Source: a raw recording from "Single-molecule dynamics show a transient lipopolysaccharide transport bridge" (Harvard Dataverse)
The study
The authors image single dye-labelled subunits (LptA, B, C, D or E) of the machine that carries LPS from the inner to the outer membrane of bacteria, inferred to be live Escherichia coli, to follow their movement and spot lifetimes.

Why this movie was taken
It is one of many tracking recordings of LptB, the cytoplasmic ATPase of the inner-membrane complex, made with and without an inhibitor of LPS synthesis (LpxC). These cells are treated; compound, dose and duration are unknown. Treatment and labelled subunit are inferred from file names. Yellow to white: labelled LptB in TIRF, which lights only the cell side next to the coverslip. Blue: cell bodies from one inverted phase-contrast still taken about 41 s earlier, repeated in every frame; it cannot show change and may be offset. 150 frames, 0.10 s apart, 0 to 15.2 s, the start of a 51 s recording. Spot-rich 30.7 µm crop, 0.080 µm per pixel, smoothed, background-subtracted, fixed contrast, no bleach or drift correction. No stimulus during the movie. Spots can vanish by bleaching, blinking or leaving the lit zone; some may be dye on the glass. Brightness and spot counts are not comparable between movies.

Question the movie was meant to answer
How do individual LptB spots behave over time, moving or staying in place, in cells treated with an LpxC inhibitor?

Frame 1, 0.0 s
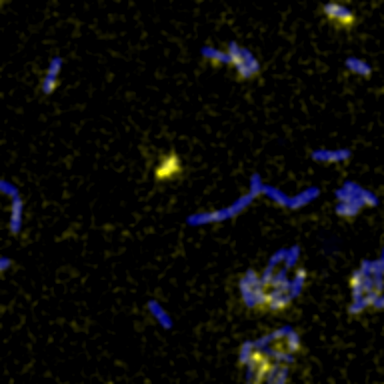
LptB is the cytoplasmic ATPase of the machine that carries LPS out of these rod-shaped bacteria, presumably E. coli. From other work, an LptB dimer bound beneath LptF and LptG powers extraction of LPS from the inner membrane (PMC6744409). LptC and an LptA bridge then pass it across the periplasm to LptD and LptE in the outer membrane. LptB's motion can therefore hint at its partners: complexes tethered by a bridge should barely move, unbridged ones should drift within the inner membrane, and unbound LptB should cross the cytoplasm too fast to form a sharp spot in 0.1 s. LpxC catalyses the committed step of LPS synthesis, so the recording asks how LptB behaves when the supply of cargo is probably reduced.

At the start, LptB signal is uneven between cells. Several compact spots and a diffuse haze lie over the crowded clusters, and a bright patch sits at one end of an isolated rod, while the long chain of cells is nearly dark, perhaps because few labelled molecules lie in the lit zone. The haze could be mobile or out-of-focus LptB, or cell background. The brightest patch lies over 4 µm from any clear cell and overlies only a small, faint object in the still, so it may be an aggregate, debris or a poorly attached cell. One frame cannot separate tethered from mobile LptB.

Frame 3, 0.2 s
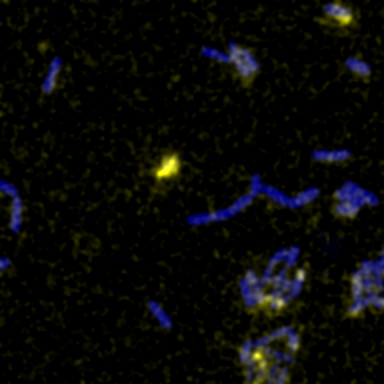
LptB spots already differ in persistence, though 0.2 s is too short to tell why. In the central cluster, spots at the outer edge of one rod and along the opposite margin stay in place across all three exposures, as does the brightest spot of the cluster below. These molecules are probably held at the membrane, but holding still this briefly does not show a bridge to the outer membrane: an inner-membrane complex diffusing at an assumed 0.05 µm²/s would move only about 0.2 µm, less than a spot's width.

Other signals are short-lived. The compact spot on the margin of the cluster beside it fades within 0.1 s, and a weaker one shows at that cluster's corner at 0.2 s. They lie about 2.6 µm apart, too far for membrane diffusion, so they are probably different molecules. The fading could be blinking, bleaching, release into the cytoplasm or departure from the lit zone. The off-cell patch has not moved.

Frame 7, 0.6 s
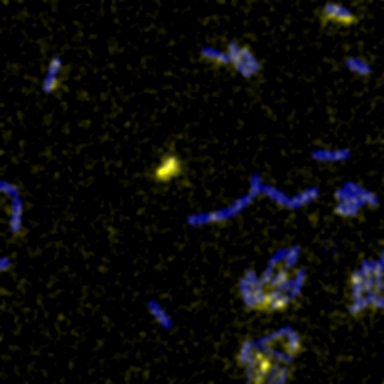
LptB spots now diverge in how long they hold. In the central cluster, the spot on the lower margin keeps its place, to within roughly 0.15 µm, through 0.6 s. At the diffusion rate assumed earlier, 0.4 s would typically carry a free complex about 0.3 µm, so this LptB is perhaps confined. One short track cannot separate an LptA bridge from slow diffusion or from a site refilled by several molecules. The spot on the outer rod edge weakens by 0.3 s and is lost by 0.5 s, which could be bleaching, blinking or departure.

In the cluster below, the brightest signal shifts about 1 µm, but both positions are lit midway. This is more likely two LptB spots, one fading as the other strengthens, than one molecule travelling. In the neighbouring cluster, the margin site that had faded relights near the same place from 0.3 s, peaking at 0.4 s. Blinking or a newly arrived LptB fits, so its earlier loss need not have been bleaching.

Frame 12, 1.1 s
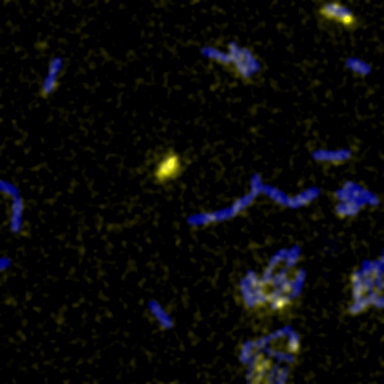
At least one LptB site is held in place on the scale of a second. The lower-margin spot in the central cluster stays within about 0.1 µm from 0.6 to 1.1 s, dimming at times. Over the 1.1 s since the start, the assumed free complex would typically wander about 0.5 µm, so this strengthens the case for confinement. A bridge, another anchor or repeated occupancy of one site remain possible. Signal just beside it spreads and brightens unevenly, then largely fades by 1.1 s, so more mobile or short-lived LptB probably shares this region.

The margin site in the neighbouring cluster stays lit near one place from 0.3 s, most compactly at 0.9 to 1.0 s, then drops sharply by 1.1 s without vanishing. Its fixed place makes it another candidate for confinement, and the abrupt drop suggests one or few dyes. The cluster below fades unevenly, brightening at 0.9 s. The isolated rod's polar LptB has kept within about 0.1 µm since the start, dimming from 0.4 s and sharpening again at 1.1 s, so this LptB is held at the pole, or its site refills, on the same scale.

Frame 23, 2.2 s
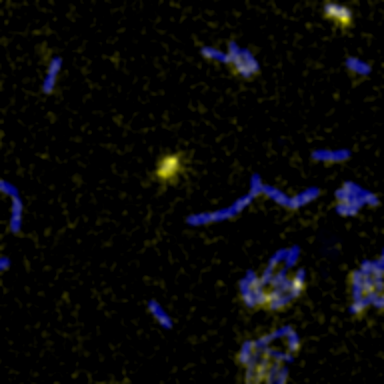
One of the longest-held LptB sites now goes dark. In the central cluster, the lower-margin spot stays within about 0.1 µm through 1.9 s, then is lost within one exposure at 2.0 s. The assumed free complex would typically wander about 0.6 µm from the start, so tethering or another anchor becomes more likely. Because the signal vanishes without drifting away, bleaching, blinking or fast release fits better than lateral escape, and its duration may reflect dye lifetime rather than bridge lifetime.

On the outer rod edge of that cluster, LptB flashes at 1.2 to 1.3 s, fades, and reappears from 1.7 s about 0.5 to 0.9 µm along the same rod. Membrane drift could cover this, but the dim gap makes a second molecule equally plausible. The neighbouring cluster's margin site dims in place from 1.1 to 1.5 s, brightens from 1.6 to 2.0 s and is lost by 2.2 s, again suggesting blinking or repeated occupancy of a fixed site. The isolated rod's polar LptB stays compact until 1.8 s, is diffuse from 1.9 to 2.1 s, and returns at the same place at 2.2 s, so that site is also held or refilled.

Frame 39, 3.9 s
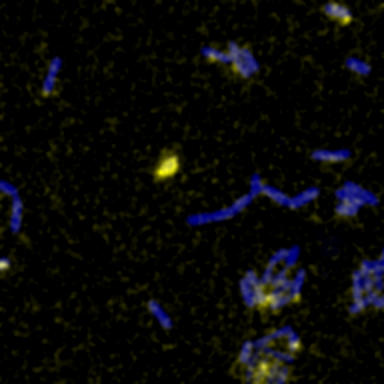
LptB now holds in place in several separate cells, but not all of it rigidly. On the outer rod edge of the central cluster, LptB that returned by 1.7 s wavers by up to about 0.3 µm until 2.8 s, then shifts about 0.6 µm back along the rod between 2.9 and 3.3 s and is gone by 3.4 s. The assumed free complex would typically cover 0.3 µm in 0.4 s, so this looks more like loosely held or slowly diffusing LptB than a rigid bridge, unless a second molecule took over. The weaker LptB spot on a rod edge in the cluster below, lit almost continuously since the start, keeps within about 0.2 µm through 3.9 s, when the assumed free complex would typically wander 0.9 µm. A bridge would explain that hold, so some LptB may still be tethered despite the inhibitor, but other anchors or a refilled site fit too.

A slender isolated rod, dark at its pole at 2.2 s, shows polar LptB by 2.6 s and onward. Confinement by the curved cap could contribute there. At 3.9 s, LptB appears about 1 µm along the central cluster's outer rod edge, after a dark gap, more likely a new molecule than a tracked move. Signal gathering near the lower margin lies about 1 µm from the spot lost at 2.0 s, so it marks a different site rather than that molecule relighting.

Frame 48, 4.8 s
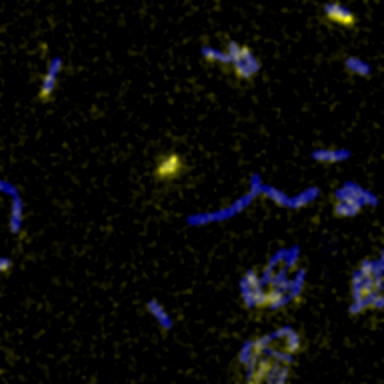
LptB in the cluster below the central one dims without leaving its place. Its rod-edge spot stays within about 0.2 µm through 4.7 s, blurring briefly along the rod at 4.1 s, and is faint by 4.8 s. Over the 4.8 s that this site has been lit almost continuously, the assumed free complex would typically have wandered 1 µm. Confinement fits better, although several molecules could have shared the site. Dimming without lateral escape again leaves bleaching, blinking or release open.

LptB elsewhere is more transient. The central cluster's outer-edge spot is gone by 4.1 s, so that was no sustained hold, while its lower margin flickers and broadens without one stable spot. The cluster at its side shows a compact site at 4.3 and 4.5 s, still visible at 4.8 s.

Polar LptB persists in both isolated rods that showed it earlier. In one, the polar spot sharpens from 4.2 s and keeps within about 0.1 µm while further signal extends along the cell edge by 4.8 s, suggesting a fixed LptB alongside other molecules.

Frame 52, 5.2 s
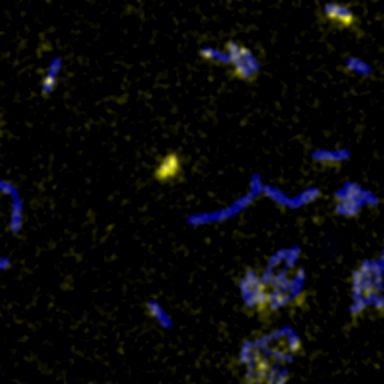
LptB's rod-edge site in the cluster below the central one recovers where it dimmed. Signal that was faint at 4.8 s strengthens from 4.9 s and stays within about 0.2 µm through 5.2 s, so the dimming was not lasting bleaching of everything there; blinking or a newly arrived LptB fits. The site has now been lit for nearly all of 5.2 s, when the assumed free complex would typically wander 1 µm, so either one LptB is anchored there or the site keeps refilling.

In the slender isolated rod, LptB is at the pole through 5.0 s, then a compact spot about 1 µm inward dominates by 5.2 s. Both positions are lit at 4.8 and 5.1 s, and the assumed free complex would cover only 0.2 µm in 0.2 s, so two molecules are likelier than one leaving the pole.

The side cluster's compact LptB site weakens in place after 5.0 s. The central cluster's lower margin keeps changing from frame to frame, consistent with mobile or short-lived LptB.

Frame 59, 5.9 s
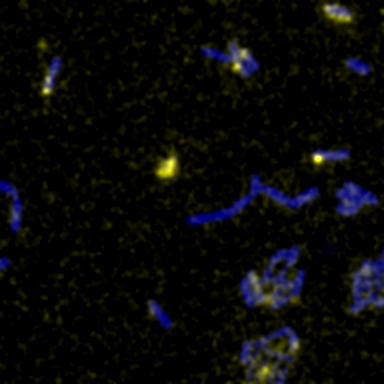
A new LptB spot forms in place at the pole of a rod that had been nearly dark. It is faint at 5.8 s and sharp and bright by 5.9 s, with no spot approaching along the cell. LptB captured at the membrane from the fast, blurred cytoplasmic pool would look like this, but so would a dye switching on, LptB entering the lit zone, or stray dye landing on the glass. The sharpness suggests it stayed put during that exposure; whether it lasts is unknown.

In the slender isolated rod, the inward LptB spot stays near its place until about 5.5 s, fades, and polar signal returns by 5.8 to 5.9 s, roughly 0.7 µm away. Alternating occupancy again fits better than one diffusing complex. An interior site in the cluster below the central one sharpens at 5.4 s and holds within about 0.2 µm through 5.8 s, then broadens: another brief hold, too short to show a bridge.

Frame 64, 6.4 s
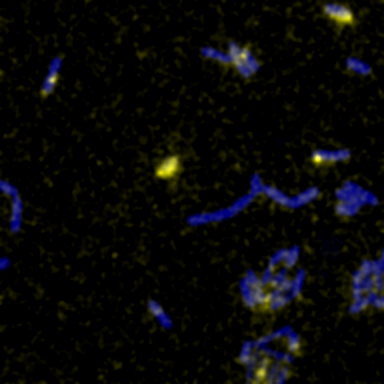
The LptB that appeared at the nearly dark rod's pole is held there rather than passing through. It stays compact and within about 0.1 µm through 6.4 s, dimming most at 6.3 s. The assumed free complex would typically wander about 0.3 µm in that time, so capture at the membrane is plausible, but confinement by the cap or dye stuck to the glass fits too.

LptB in the cluster below the central one behaves differently. Its interior spot resharpens by 6.0 s, then shifts gradually by roughly 0.3 µm by 6.4 s without going dark. That matches slow membrane diffusion, though neighbouring molecules trading brightness could mimic it.

In the slender isolated rod, LptB again brightens about 1 µm inward while the polar signal weakens. Both are lit at 6.2 and 6.3 s, supporting separate molecules at reused sites. In the small cluster with a protruding rod, one edge spot fades after 6.0 s while its neighbour flickers in place.

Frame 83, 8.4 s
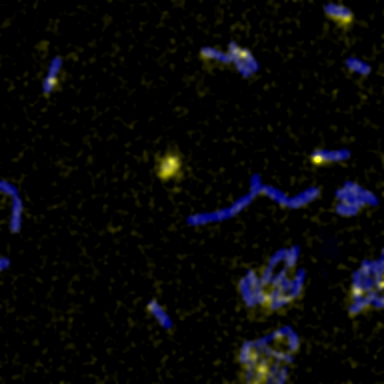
LptB at the pole of the formerly dark rod is the brightest and steadiest long hold in this stretch. It stays compact and within about 0.1 µm from 5.9 to 8.4 s, when the assumed free complex would typically wander 0.7 µm. Anchoring fits well, perhaps by a bridge that survives treatment, but the cap or dye stuck to the glass could also hold it.

It is not alone. In the slender rod, the inward LptB is lit in every exposure and keeps within about 0.1 µm, while the polar signal has largely gone. The interior LptB in the cluster below the central one stays within about 0.2 µm from 6.4 s, varying in sharpness, so its earlier shift did not continue, which weakens my reading of slow free diffusion. That cluster's long-lived rod-edge LptB fades in place after 7.6 s, again without a visible escape.

In the cluster beside the central one, two compact LptB spots about 2 µm apart appear between 7.8 and 8.1 s and remain at 8.4 s, suggesting new binding or dyes switching on. The central cluster's lower margin still flickers.

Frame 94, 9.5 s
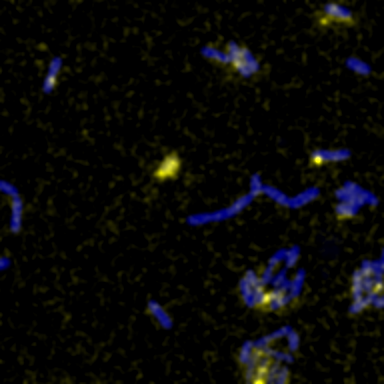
LptB at the pole of the formerly dark rod is still anchored. It stays compact and within about 0.1 µm through 9.5 s, now 3.6 s after it appeared, when the assumed free complex would typically wander 0.85 µm. More LptB signal lights along this rod at 9.1 s and is gone by 9.3 s while the polar spot stays put, so one cell probably holds both fixed and short-lived molecules. Dye stuck to the glass remains possible for the pole. The slender rod's inward LptB and the interior LptB in the cluster below also keep their places throughout, so lasting holds are spread over several cells.

The two spots in the side cluster had largely lost their compact form by 8.6 s, so neither was a long hold; one site relights by 9.2 s, roughly 0.4 µm from its earlier place, possibly as a different molecule. The central cluster's lower margin sharpens at 9.0 s, dims, then flares at 9.5 s, again favouring blinking or repeated occupancy. In the rod that earlier showed intense, spreading polar signal, LptB lights several places along the cell, and at 9.4 s a new compact spot appears beyond the opposite end, with none seen approaching. It lies about 0.7 µm outside the rod's outline in the still, so it is either LptB in a cell that has shifted or dye on the glass.

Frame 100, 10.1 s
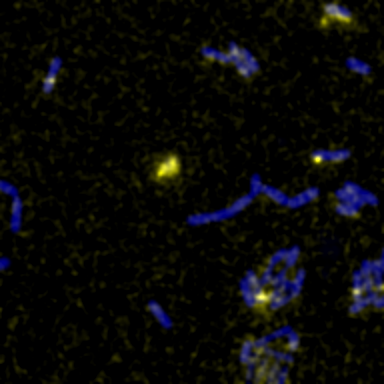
LptB at the pole of the formerly dark rod remains held, within about 0.1 µm through 10.1 s. It is now 4.2 s since it appeared, when the assumed free complex would typically wander 0.9 µm. Its signal is steady, and cap confinement or dye on the glass still competes with a bridge.

In the central cluster, the lower-margin LptB loses its compact form by 9.7 s, stays diffuse through 9.9 s, then sharpens again by 10.0 s, roughly 0.3 to 0.4 µm away. Membrane diffusion could cover that distance, but the diffuse gap hides the path, so another molecule at a nearby site fits as well.

A long hold ends in the cluster below. Its interior LptB, kept within about 0.2 µm since 6.4 s, is compact through 10.0 s and lost in the next exposure without visible lateral escape, leaving bleaching, blinking or release possible; the assumed free complex would typically have wandered 0.85 µm in those 3.6 s. In the side cluster, two spots about 2 µm apart are lit at 10.1 s, a separation like that of the earlier pair, so LptB may be reusing those sites. The new spot beyond the end of the short rod with spreading signal stays within about 0.1 µm.

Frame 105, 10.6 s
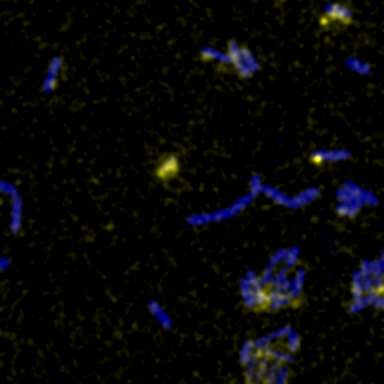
LptB at the formerly dark rod's pole remains anchored, still compact and within about 0.1 µm, 4.7 s after appearing. It dims at 10.3 s and recovers in place by 10.4 s, so a brief weakening here is flicker rather than release. Dye on the glass is still not excluded.

In the central cluster, LptB near the lower margin sharpens again at 10.3 s and is brightest at 10.4 s, about 0.3 to 0.4 µm along from its 10.1 s position, then broadens by 10.6 s. The assumed free complex would typically wander 0.25 to 0.3 µm in that time, so diffusion is plausible here, as are neighbouring molecules taking turns.

The slender rod's inward LptB, fixed within about 0.1 µm from 6.1 to 9.9 s, now loosens or is replaced: it wavers, sits about 0.3 µm nearer the pole at 10.3 s, goes dark at 10.4 to 10.5 s and is faintly lit again close by at 10.6 s. Elsewhere LptB is brief. A sharp spot in the compact cluster beyond the chain is bright only in the 10.3 s exposure, consistent with a short encounter or a blink, and one of the side cluster's two spots is lost while the other persists.

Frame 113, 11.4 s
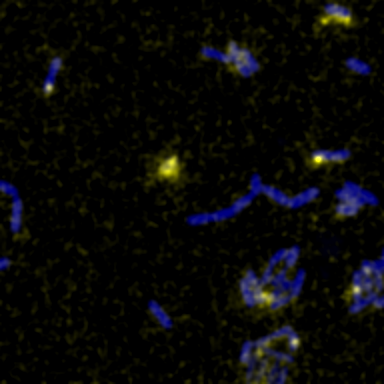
LptB in the slender rod now visibly moves. From the faint spot near the inward site at 10.6 s, it shifts about 0.4 µm toward the pole by 10.9 s while lit in every exposure, then stays near there until 11.4 s. It stops about 0.4 µm short of the earlier polar site. The assumed free complex would typically cover about 0.25 µm in 0.3 s, so this fits an unbridged complex diffusing in the inner membrane, perhaps the LptB that had been fixed inward until 9.9 s. A neighbouring molecule taking over, or the cell rocking, is less likely but possible.

LptB at the formerly dark rod's pole remains anchored, compact and within about 0.1 µm through 11.4 s. It has now lasted 5.5 s, when the assumed free complex would typically wander about 1 µm. More signal lights along the rod beside it at 11.4 s, again pairing a fixed spot with briefer LptB. Dye on the glass is still possible.

In the central cluster, the lower-margin LptB sharpens in place, peaks at 10.9 to 11.0 s, then dims and broadens; this brief hold does not exclude slow diffusion. The side cluster's two sites are both lit at 11.0 to 11.1 s, then only the outer one is by 11.4 s, so these are separate molecules. A corner spot in the cluster below sharpens by 11.3 s within about 0.3 µm of the rod-edge site that faded after 7.6 s, suggesting reoccupation.

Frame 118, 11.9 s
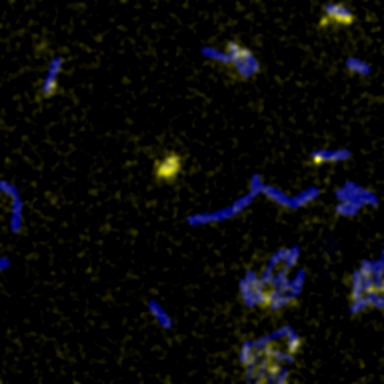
LptB at the formerly dark rod's pole stays anchored within about 0.1 µm, now 6.0 s after appearing, when the assumed free complex would typically wander 1.1 µm. The signal beside it along the rod has largely faded, repeating the pairing of fixed and brief LptB. Dye on the glass is still not excluded.

The slender rod's LptB keeps moving: it leaves its place near the pole and by 11.9 s lies about 0.3 to 0.4 µm back toward mid-cell, lit throughout, which supports membrane diffusion.

In the central cluster, lower-margin LptB stays within about 0.2 to 0.3 µm while its sharpness varies, then dims by 11.9 s. Free diffusion could cover that in 0.5 s, so this hold adds little. The corner LptB in the cluster below keeps its place but broadens. The side cluster's outer site loses its compact spot by 11.7 s, and by 11.9 s signal lies about 1 µm inward, too far for likely diffusion; another molecule fits better.

Within the off-cell patch, the brightest point switches between positions about 1 µm apart, so it probably holds several emitters, as in an aggregate, debris or a poorly attached cell, rather than one stuck dye.

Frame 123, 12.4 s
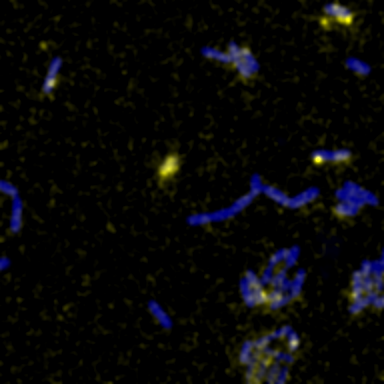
LptB at the formerly dark rod's pole is still anchored, compact and within about 0.1 µm, now 6.5 s after it appeared. Signal elsewhere on this rod is weak and changeable until LptB gathers near the opposite end at 12.4 s, nearly 2 µm away, so that is probably another molecule. Cap confinement or dye on the glass could still explain the fixed spot.

In the central cluster, lower-margin LptB sharpens at 12.1 s, spreads at 12.2 to 12.3 s, then reforms about 0.3 µm away by 12.4 s. The assumed free complex would typically cover 0.25 µm, so either diffusion or a neighbouring molecule fits. The slender rod's LptB goes on wavering by 0.1 to 0.2 µm between exposures, unlike its steady hold before 10 s.

The corner LptB in the cluster below has stayed within about 0.2 µm since 11.3 s, when 0.5 µm would be expected, making it a modest candidate for tethering. In the cell with intense edge signal, two LptB spots about 1.9 µm apart stand out clearly: the polar one, and the one that appeared beyond the opposite end at 9.4 s and has kept within about 0.1 µm for 3 s. Both look fixed, though the second may be dye on the glass.

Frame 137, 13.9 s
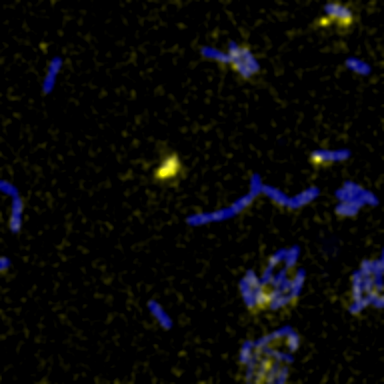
LptB at the formerly dark rod's pole holds within about 0.1 µm through 13.9 s, where it dims only slightly, within its usual flicker. By then it has lasted 8.0 s, when the assumed free complex would typically wander 1.3 µm; dye on the glass remains possible.

The slender rod's moving LptB is lost. It drifts about 0.4 µm further toward mid-cell and across the rod by 13.0 s and is gone in the next exposure. From 10.6 to 13.0 s its displacement grew with time as in diffusion at roughly 0.03 µm²/s, while the fixed spots' did not, so this is the clearest case of mobile, probably unbridged LptB. Its end, like that of the corner spot in the cluster below, which stays compact through 13.0 s, about 1.7 s in all, and then fades, could be bleaching, blinking or release, so neither duration measures a bridge's lifetime.

In the central cluster, LptB on one rod's edge keeps within about 0.2 µm from 12.6 to 13.7 s, and the lower-margin signal within about 0.3 µm, before both lose sharpness. About 0.5 µm would be expected, so these are weak candidates for confinement, with shared sites still possible.

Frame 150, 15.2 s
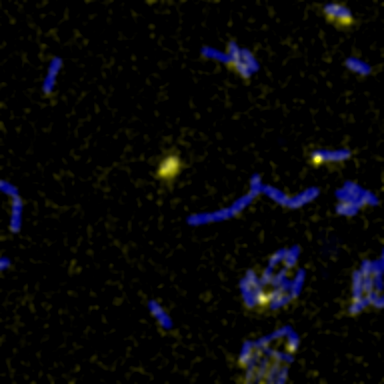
LptB at the formerly dark rod's pole is still held, staying compact and within about 0.1 µm through 15.2 s with only brief dimming. It has lasted 9.3 s, when the assumed free complex would typically wander 1.4 µm. A bridge, the cap or dye on the glass remain possible.

In the cell with paired spots, the one beyond the rod's end is lost at 14.7 s in a single exposure, after 5.3 s within about 0.1 µm, as expected of one or few dyes bleaching, blinking or releasing. Its polar partner stays, confirming independent emitters, and has been lit at the same place for most of the recording.

In the central cluster, lower-margin LptB sharpens at 14.3 s and keeps within about 0.1 to 0.2 µm to the end, dimming at 14.8 s. About 0.4 µm would be expected, so this is a modest candidate for confinement. The rod-edge LptB that had faded there is lit again near its earlier place from 14.2 s. In the cluster below, interior LptB fades while the rod-edge corner site relights by 14.0 to 14.5 s and persists, more reuse of earlier places.

Some LptB is therefore probably anchored in these treated cells, alongside briefer and mobile spots; without untreated cells, the inhibitor's effect cannot be judged.

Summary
LptB is the ATPase that, from other work, powers LPS extraction from the inner membrane through LptF and LptG; LptC and an LptA bridge then carry LPS to LptD and LptE in the outer membrane. Bridged complexes should stay put, while unbridged ones should drift. In E. coli, blocking LpxC lowered LptA and LptD levels (PMC8727689), so bridges may be scarcer in treated cells.

In these LpxC-inhibited cells, LptB showed lasting, brief and moving spots. At 5.9 s LptB appeared at a nearly dark rod's pole and stayed within about 0.1 µm through 15.2 s. Another rod kept a polar spot in place for most of the movie, and a second spot just beyond its other end held from 9.4 to 14.6 s, then vanished in one exposure. In the cluster below the central one, a rod-edge site stayed lit almost continuously from 0 to 7.6 s and an interior spot held from 6.4 to 10.0 s. The central cluster's lower-margin spot held until 1.9 s, then went dark without drifting away.

The slender rod showed both behaviours. Its inward LptB stayed within about 0.1 µm from 6.1 to 9.9 s; after a short dark gap, a spot beside that site wandered toward the pole and back from 10.6 to 13.0 s, with diffusion of roughly 0.03 µm²/s, and was then lost.

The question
The movie answers much of it. Some LptB stays in place for seconds, in several separate cells; some lasts only one to a few exposures, such as the flash at 10.3 s; and at least one spot moves continuously at a speed expected of a complex in the inner membrane (10.6 to 13.0 s). A shift of about 0.6 µm along a central-cluster rod at 2.9 to 3.3 s may be another. Many other apparent moves could be neighbouring molecules trading brightness.

Immobility suggests anchoring but does not show an LptA bridge: TonB, another inner-membrane protein, is confined to about 0.27 µm (PMC5147803), sites may refill, and the brightest polar spot or the off-cell one could be dye on the glass. Spot losses mix bleaching, blinking and release. Two untreated recordings from the same study also contain fixed spots lasting 4 s or more, in one of them a full 15 s, and in the other a spot that drifts. Holding is therefore not peculiar to treated cells, but the inhibitor's effect cannot be judged from so few movies.

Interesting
The slender rod's LptB may have been caught switching from fixed to mobile at about 10 s, as a bridge breaking would look. I am fairly confident of the motion, less so that it is one molecule, because of the dark gap. Counting such switches in many cells, with and without the inhibitor and with LptA depleted, would test it.

LptB returned to the same places, notably the rod-edge corner of the cluster below (0 to 7.6, 11.3 to 13.0 and from 14.0 s). The membrane may have preferred docking sites, perhaps set by outer-membrane LptD, or the dyes may blink. I am moderately sure of the recurrence, unsure of its cause. Measuring dark times in fixed cells and imaging LptD in a second channel would separate these.

LptB signal was sparse in the long chain yet plentiful in crowded clusters. Expression, labelling or contact with the coverslip could differ; the contrast is clear, its cause unknown. Total-LptB fluorescence with a uniform membrane dye would tell.

